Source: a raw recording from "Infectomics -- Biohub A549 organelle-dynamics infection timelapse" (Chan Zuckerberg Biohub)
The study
Live human lung adenocarcinoma cells (A549) carrying a fluorescent organelle reporter are imaged in 3D over time on Mantis, a combined label-free and light-sheet microscope, with or without virus. With this marker, the archive has uninfected control fields and fields given dengue virus at MOI 5.

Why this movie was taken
It is one of 8 uninfected control fields (well B1; no virus or vehicle added), for comparison with the dengue wells. It was not chosen for what it shows and may be uneventful. Top panel: fluorescence, green = SEC61B (endoplasmic reticulum). A viral sensor (magenta) is listed, but this well shows only background there, so its cells appear to lack it. Bottom panel: label-free phase of the same field, one plane. 0.189 µm per pixel; 125 frames, 10 min apart, from 4 h to 24.67 h after the other wells were infected (taking the archive's time as the first frame). No clock is printed. The fluorescence is a projection that may not span the cells' whole depth, shown at gamma 0.7 with fixed contrast; the brightest parts can saturate. Bleaching, drift and focus were not corrected. Fields of one well can overlap.

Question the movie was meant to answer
Without virus, do the reticulum's distribution and brightness, and the cells' shape, position, number and condition, change over about 20 h, and if so how?

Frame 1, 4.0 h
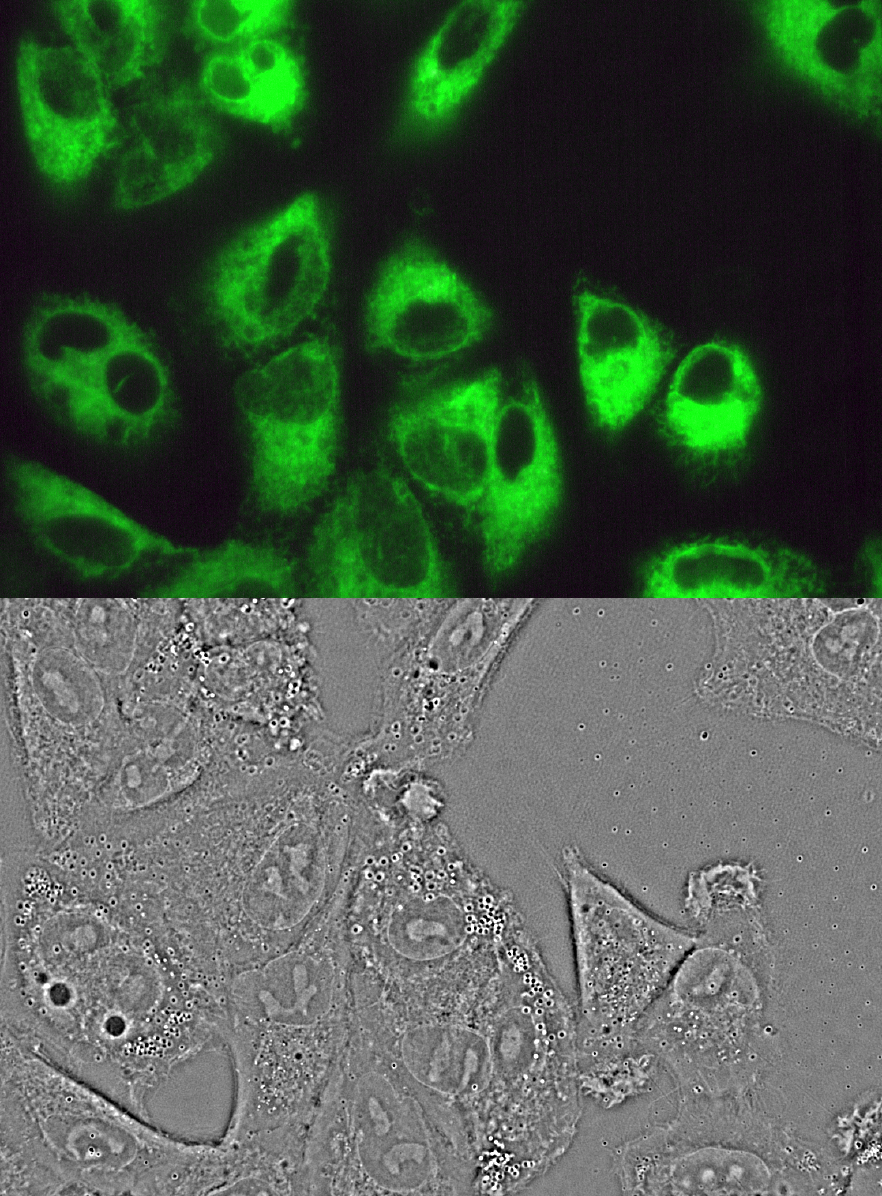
These are A549 lung carcinoma cells whose endoplasmic reticulum (ER) is marked by SEC61B, a membrane-anchored subunit of the translocon through which new secretory and membrane proteins enter the ER. The ER is one continuous membrane system: the nuclear envelope, dense perinuclear ER and peripheral tubules that motors and microtubules extend and remodel. Dengue virus is known to build its replication sites from this membrane, so these untreated cells show how much the ER shifts through migration, division and culture alone.

At the start the cells look healthy and in interphase: phase shows intact nuclei with prominent nucleoli, and no cell is clearly rounded for mitosis. SEC61B outlines the nuclei and is often densest on one side, fraying into fine tubules at the margin. A paler spot within the dense ER of the triangular cell is probably the centrosome–Golgi region. Brightness differs widely between neighbours, probably from reporter expression and cell thickness. Cells bordering open substrate raise ruffles, suggesting active, motile edges. One cell at the left appears binucleate and holds two large vacuole- or droplet-like bodies; several others carry many refractile granules, possibly lipid droplets or lamellar bodies, so vesicle-rich cytoplasm exists here without virus.

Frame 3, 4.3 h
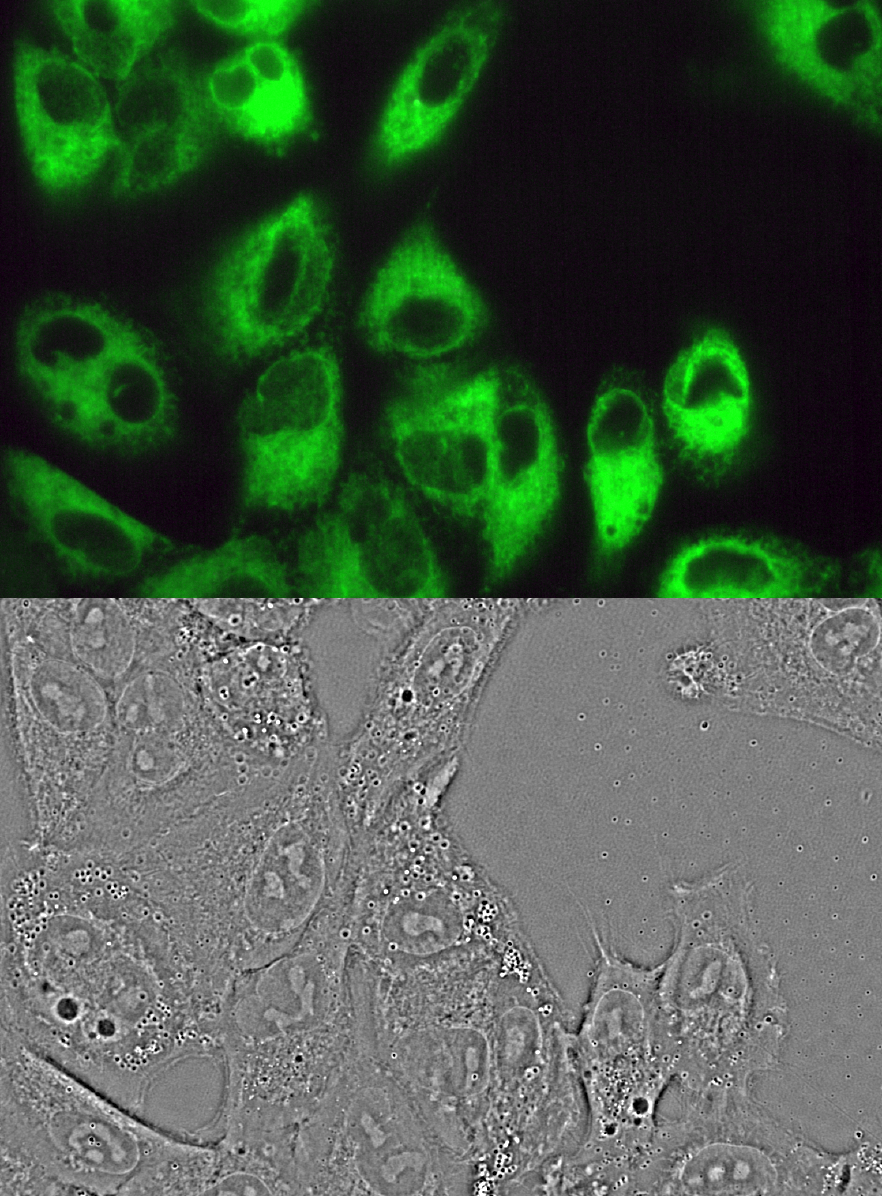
The triangular cell is migrating: it retracts its pointed end and advances its opposite, ruffled end, leaving thin spikes at the rear, probably retraction fibres. Nucleus and ER travel together. The densest ER leads and the nucleus trails, consistent with the usual centrosome-in-front polarity of many migrating cells, with the rear pulled in by actomyosin.

In phase, one large dark vacuole is visible near this cell's front by 4.2 h and two by 4.3 h, where SEC61B shows at least one matching hole. Since dense nucleoli appear bright, these dark bodies are probably fluid-filled. Macropinosomes sealed from the ruffles would fit their place and speed, though closure is not seen; uninfected cells can therefore make ER-excluding vacuoles within minutes.

The neighbour's ruffle gives way to a flat lamella, while the ER of the central cell is drawn into a point toward its narrowing protrusion. The upper-right cell raises a new ruffle. No cell divides or dies.

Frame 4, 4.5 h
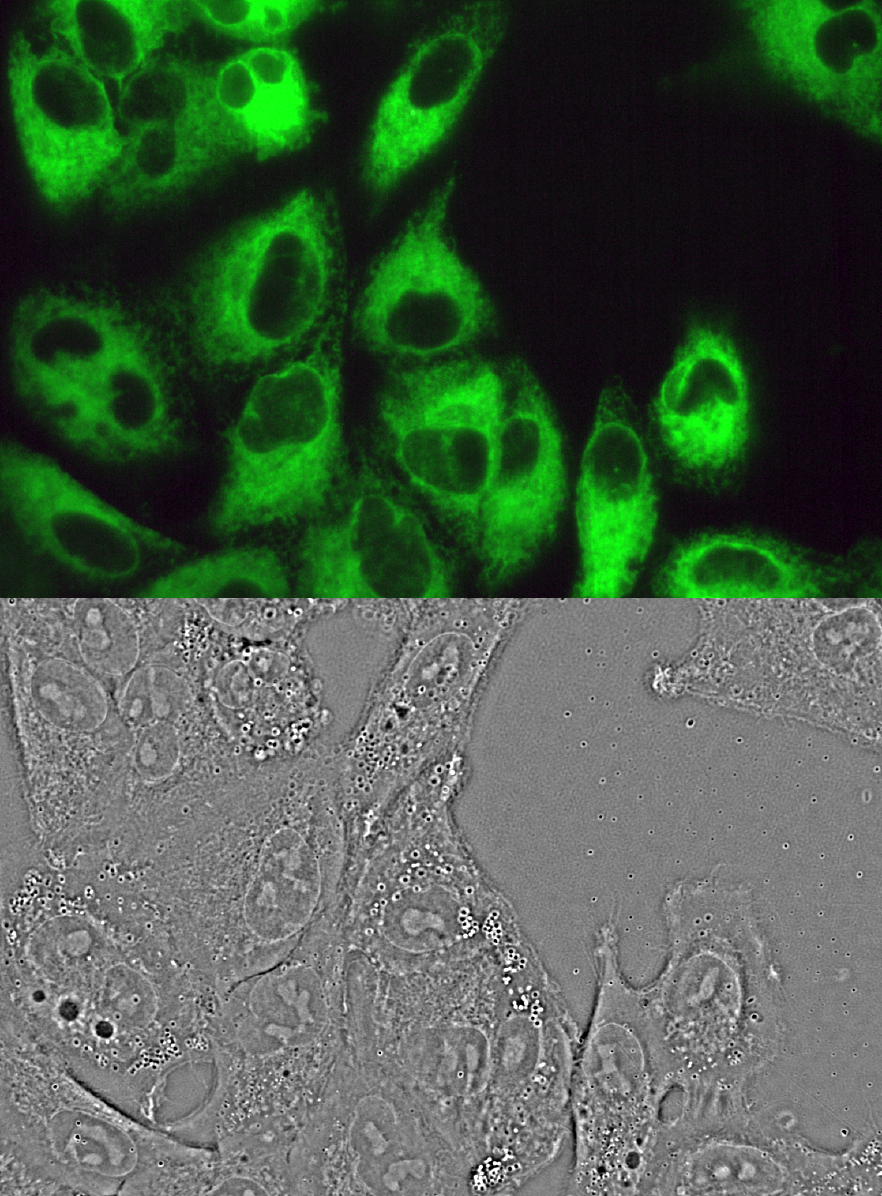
The triangular cell keeps migrating: its ER mass and nucleus shift further in the same direction, and the several rear spikes have consolidated into one thin tail. Fine ER tubules now reach toward that tail, probably along surviving microtubules or left behind as the body moves off. Of its two large vacuoles, phase clearly shows only one, smaller; shrinkage would suit macropinosomes, but it may simply be out of plane.

The central cell's ER fills more of its narrow protrusion, ending in separate tubules, so the network follows the cell's changing shape. The upper-right cell draws its ruffling corner into a longer point while the adjoining edge becomes concave, as expected if actin pushes out the tip and contractile tension pulls in the side. Neighbours at lower left advance into the small gap between them, which narrows.

Nuclear rims and folds sharpen across many cells at once, so this is probably focus rather than ER reorganization. No cell divides or dies.

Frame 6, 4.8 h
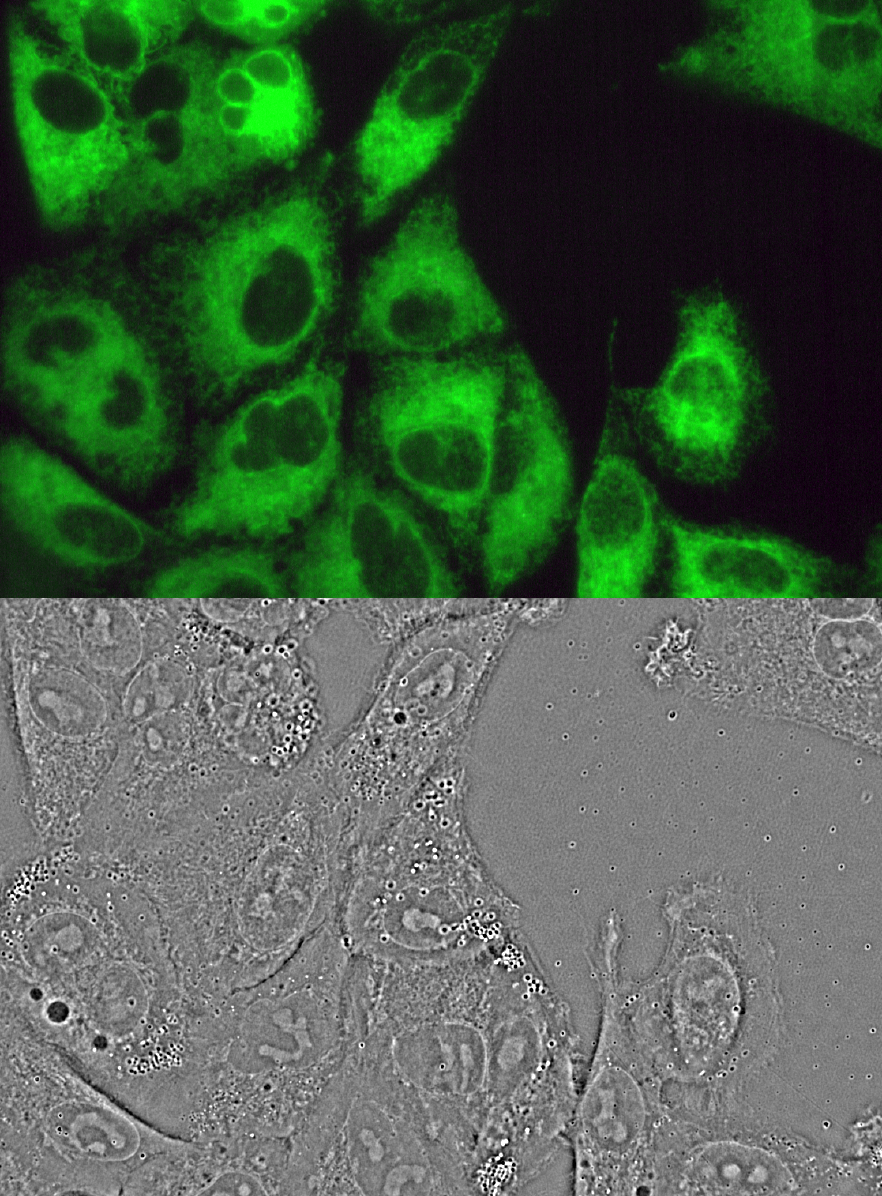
The sheet keeps its continuity as cells crawl. Neighbouring lamellae at lower left have now met and covered the small open gap between them, leaving no bare substrate there. The triangular cell continues away from its tail, and SEC61B traces a single thin strand far into that tail, so some ER stays connected to the trailing end instead of leaving with the nucleus.

The upper-right cell's ruffle shrinks at 4.7 h and then a larger one rises, a protrude-and-fold-back cycle. ER now occupies the corner behind it, following the actin-driven advance. The central cell's drawn-out ER tip looks blunter and broader, but phase still shows the granule-filled protrusion, so the ER has probably spread within the arm, or its finest tubules left the plane, rather than the arm being lost.

Lobes deepen in the nucleus of the cell below left of it, and the bright, rounded cell shows a third ER-rimmed compartment, perhaps a nuclear lobe. Nuclear outlines soften in several other cells at once, so a lower focal plane may contribute. No division or death is visible.

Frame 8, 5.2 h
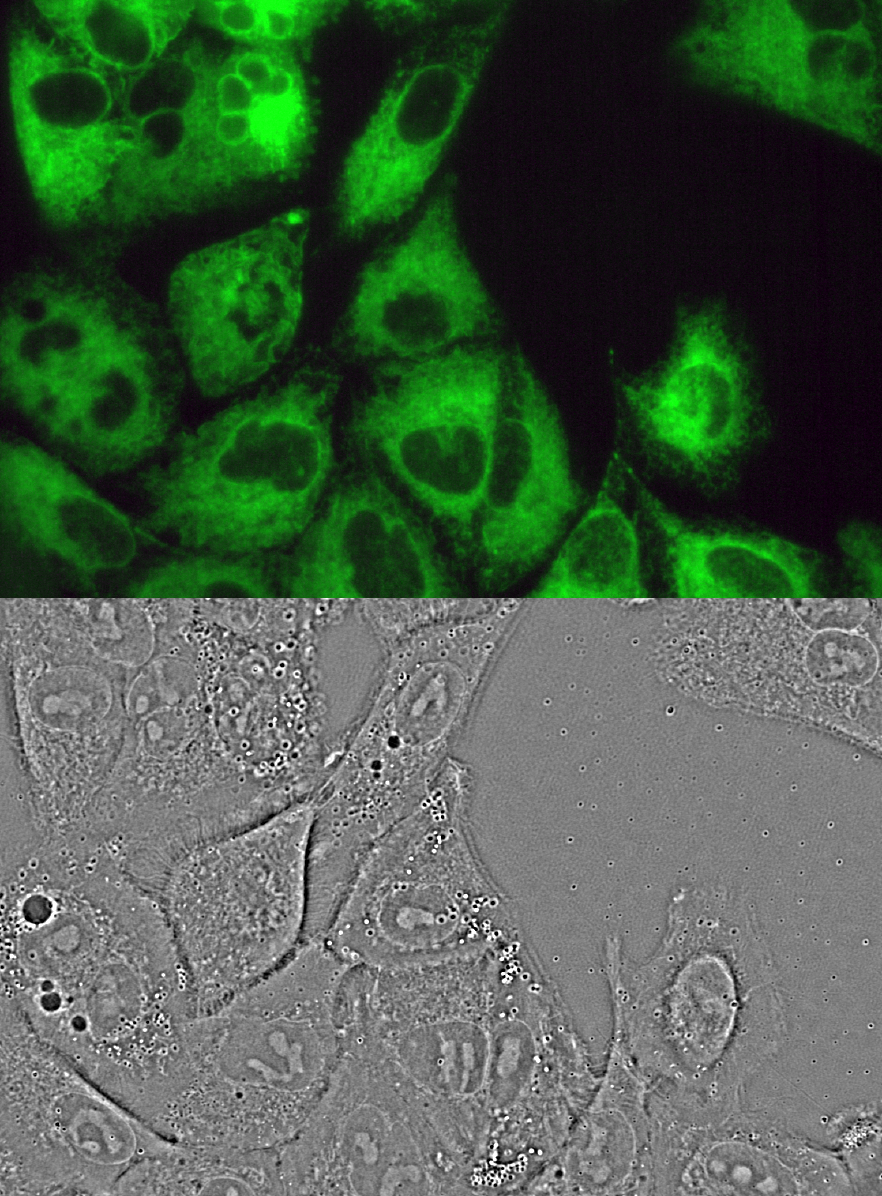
The large flat cell left of the central cell enters mitosis. At 5.0 h SEC61B still encloses its nucleus, but the nucleoli are no longer distinct in phase, consistent with prophase disassembly. By 5.2 h the nuclear outline has broken down, the ER reaches into its former territory, and an irregular, ER-poor ring remains, probably condensed prometaphase chromosomes around a forming spindle. Cortical contraction and loss of adhesion would explain the rapid drawing-in, with many fine retraction fibres left toward its neighbours. The ER packs into a smaller outline, with a bright patch at one retained corner.

The binucleate cell gains another large, dark, ER-excluding vacuole, by growth, fusion or movement into plane. The bright, rounded cell shows four ER-rimmed compartments, favouring a multilobed nucleus or several nuclei, and its granules are more spread out. The triangular cell moves on, its tail ER now a beaded strand, while the upper-right cell's ruffle flattens into lamella.

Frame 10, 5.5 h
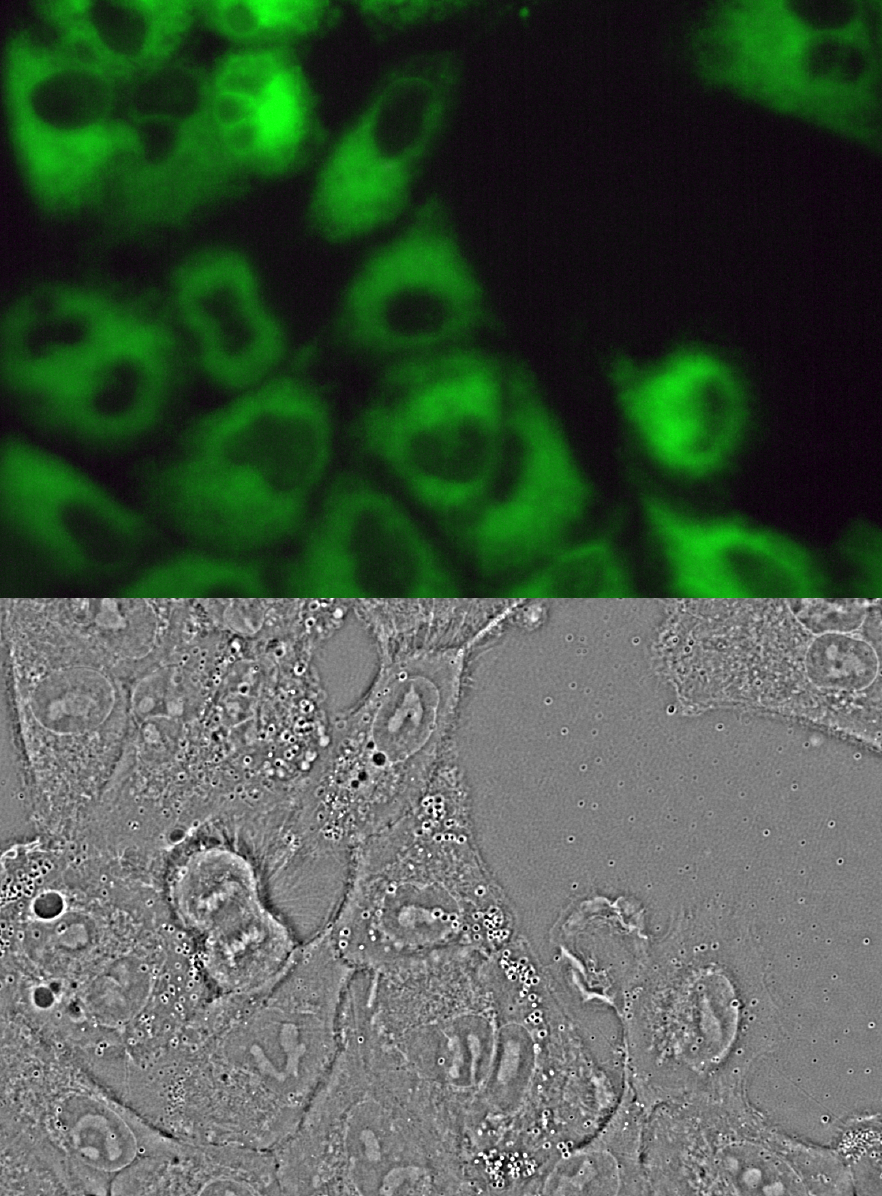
The mitotic cell passes from nuclear breakdown to early cytokinesis in roughly 20 to 30 minutes, so its spindle checkpoint was satisfied without long delay. At 5.3 h it is nearly round, with SEC61B in a thick shell around one ER-poor centre, probably the spindle and chromosomes. By 5.5 h phase shows a chromatin plate in each half and a deep furrow, consistent with late anaphase, when an actomyosin ring pinches the equator. The ER follows the dumbbell outline and lies in both halves, so each daughter inherits existing network. Retraction fibres still anchor the cell to its former footprint.

A second migrating cell, the elongated one just above the central cell, which also holds two dark vacuoles, pulls in its tail, leaving fibres behind, and moves its ER and nucleus forward. The triangular cell has nearly crawled out of view; where its last thin spike stood beside the isolated right-hand cell, a broad, ruffled lamella rises, with little detectable ER, as expected when actin protrusion outruns the reticulum. Fine tubules blur everywhere at 5.5 h, a loss of fluorescence focus rather than ER collapse.

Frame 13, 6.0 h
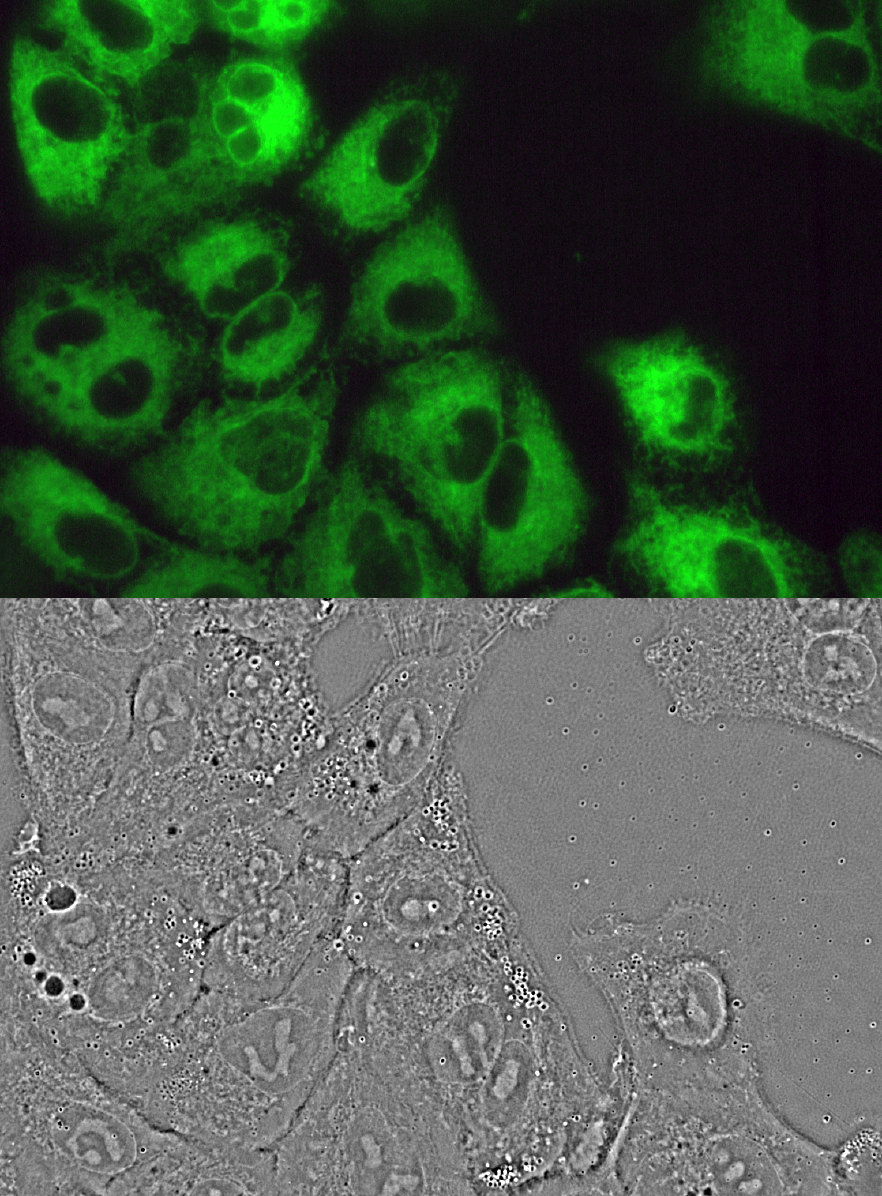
The divided cell exits mitosis, and its two daughters rebuild interphase architecture within about 30 minutes. By 5.7 h they are separate, flattened bodies, and SEC61B already surrounds small, irregular ER-poor areas, consistent with ER membrane re-enclosing the chromatin. By 5.8 h these are crescent-shaped nuclei; by 6.0 h they are larger ovals with distinct rims, and small bright bodies in phase suggest returning nucleoli. Resumed nuclear import probably drives this growth. The nuclei now face each other across the shared border, with most ER behind them and fine tubules reaching the margins. Readhesion lets the daughters respread and close the bare gap to their right; final abscission cannot be resolved.

The triangular cell migrates out of the field, a loss by movement rather than death. The binucleate cell gains several smaller dark vacuoles at its left margin by 5.8 h, some with matching ER holes, while those in the remaining migrating cell shrink or leave the plane. The isolated cell's ruffle settles into flat lamella. ER networks sharpen together, confirming the earlier blur was focus.

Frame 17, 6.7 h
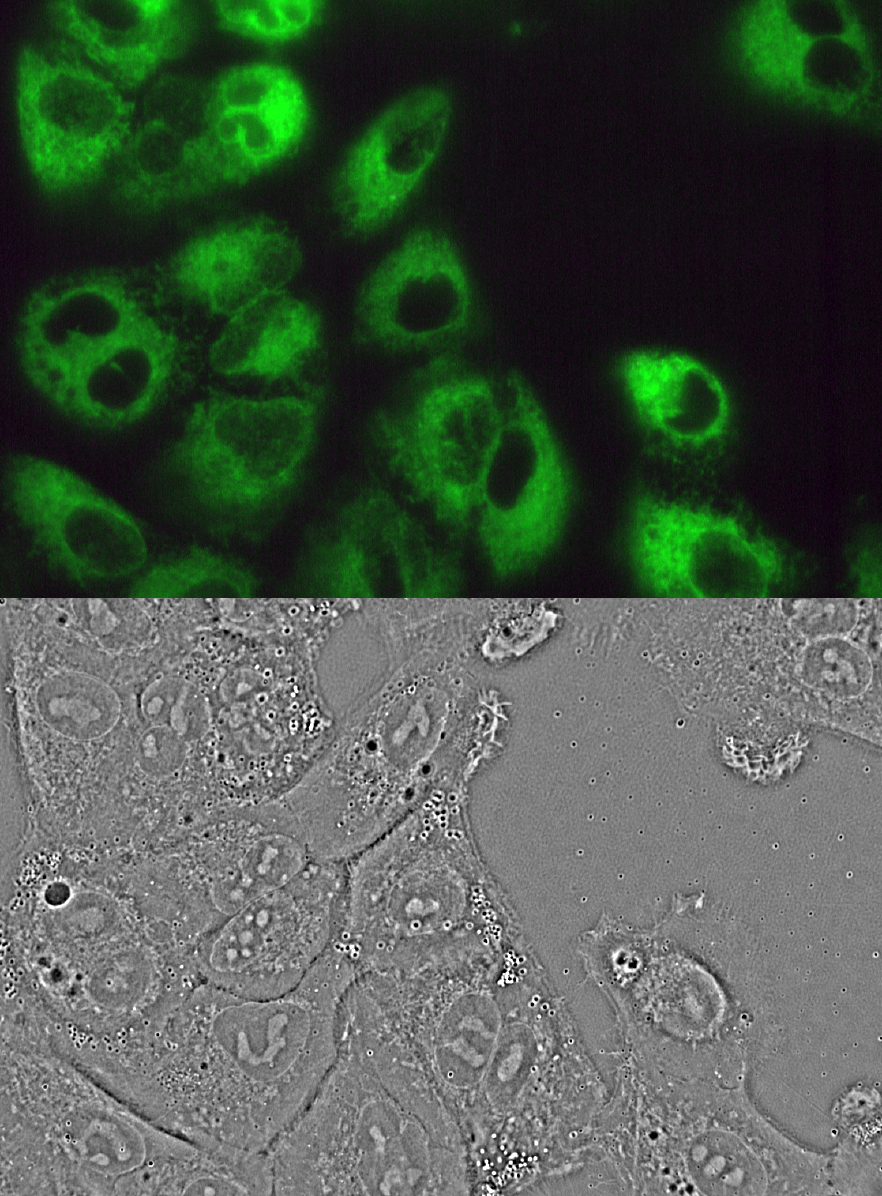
The newborn daughters continue rebuilding interphase nuclei while staying side by side. Already by 6.3 h SEC61B outlines larger, lobed nuclei, and phase shows several small, round nucleoli in both of them, about an hour after their mother's nuclear envelope broke down and 50 minutes after the furrow. This is consistent with ribosomal RNA synthesis resuming at multiple sites; by 6.7 h fewer, larger nucleoli stand out in the lower daughter, as if some have begun to fuse. Most ER remains behind the nuclei; a pale spot in the upper daughter's dense ER could mark its centrosome–Golgi region.

Cells facing open substrate now ruffle strongly: the migrating cell's free side and the large upper-right cell both carry tall folds by 6.7 h. The isolated cell raises a compact fold over its ER-rich side at 6.5 h, and round, vacuole-like bodies occupy that spot ten minutes later. This supports macropinocytosis, although without a fluid tracer sealing remains unproven. The migrating cell again shows several dark vacuoles.

Peripheral tubules fade across the field at 6.7 h, probably from a focal shift rather than ER retraction. No new division or death is visible.

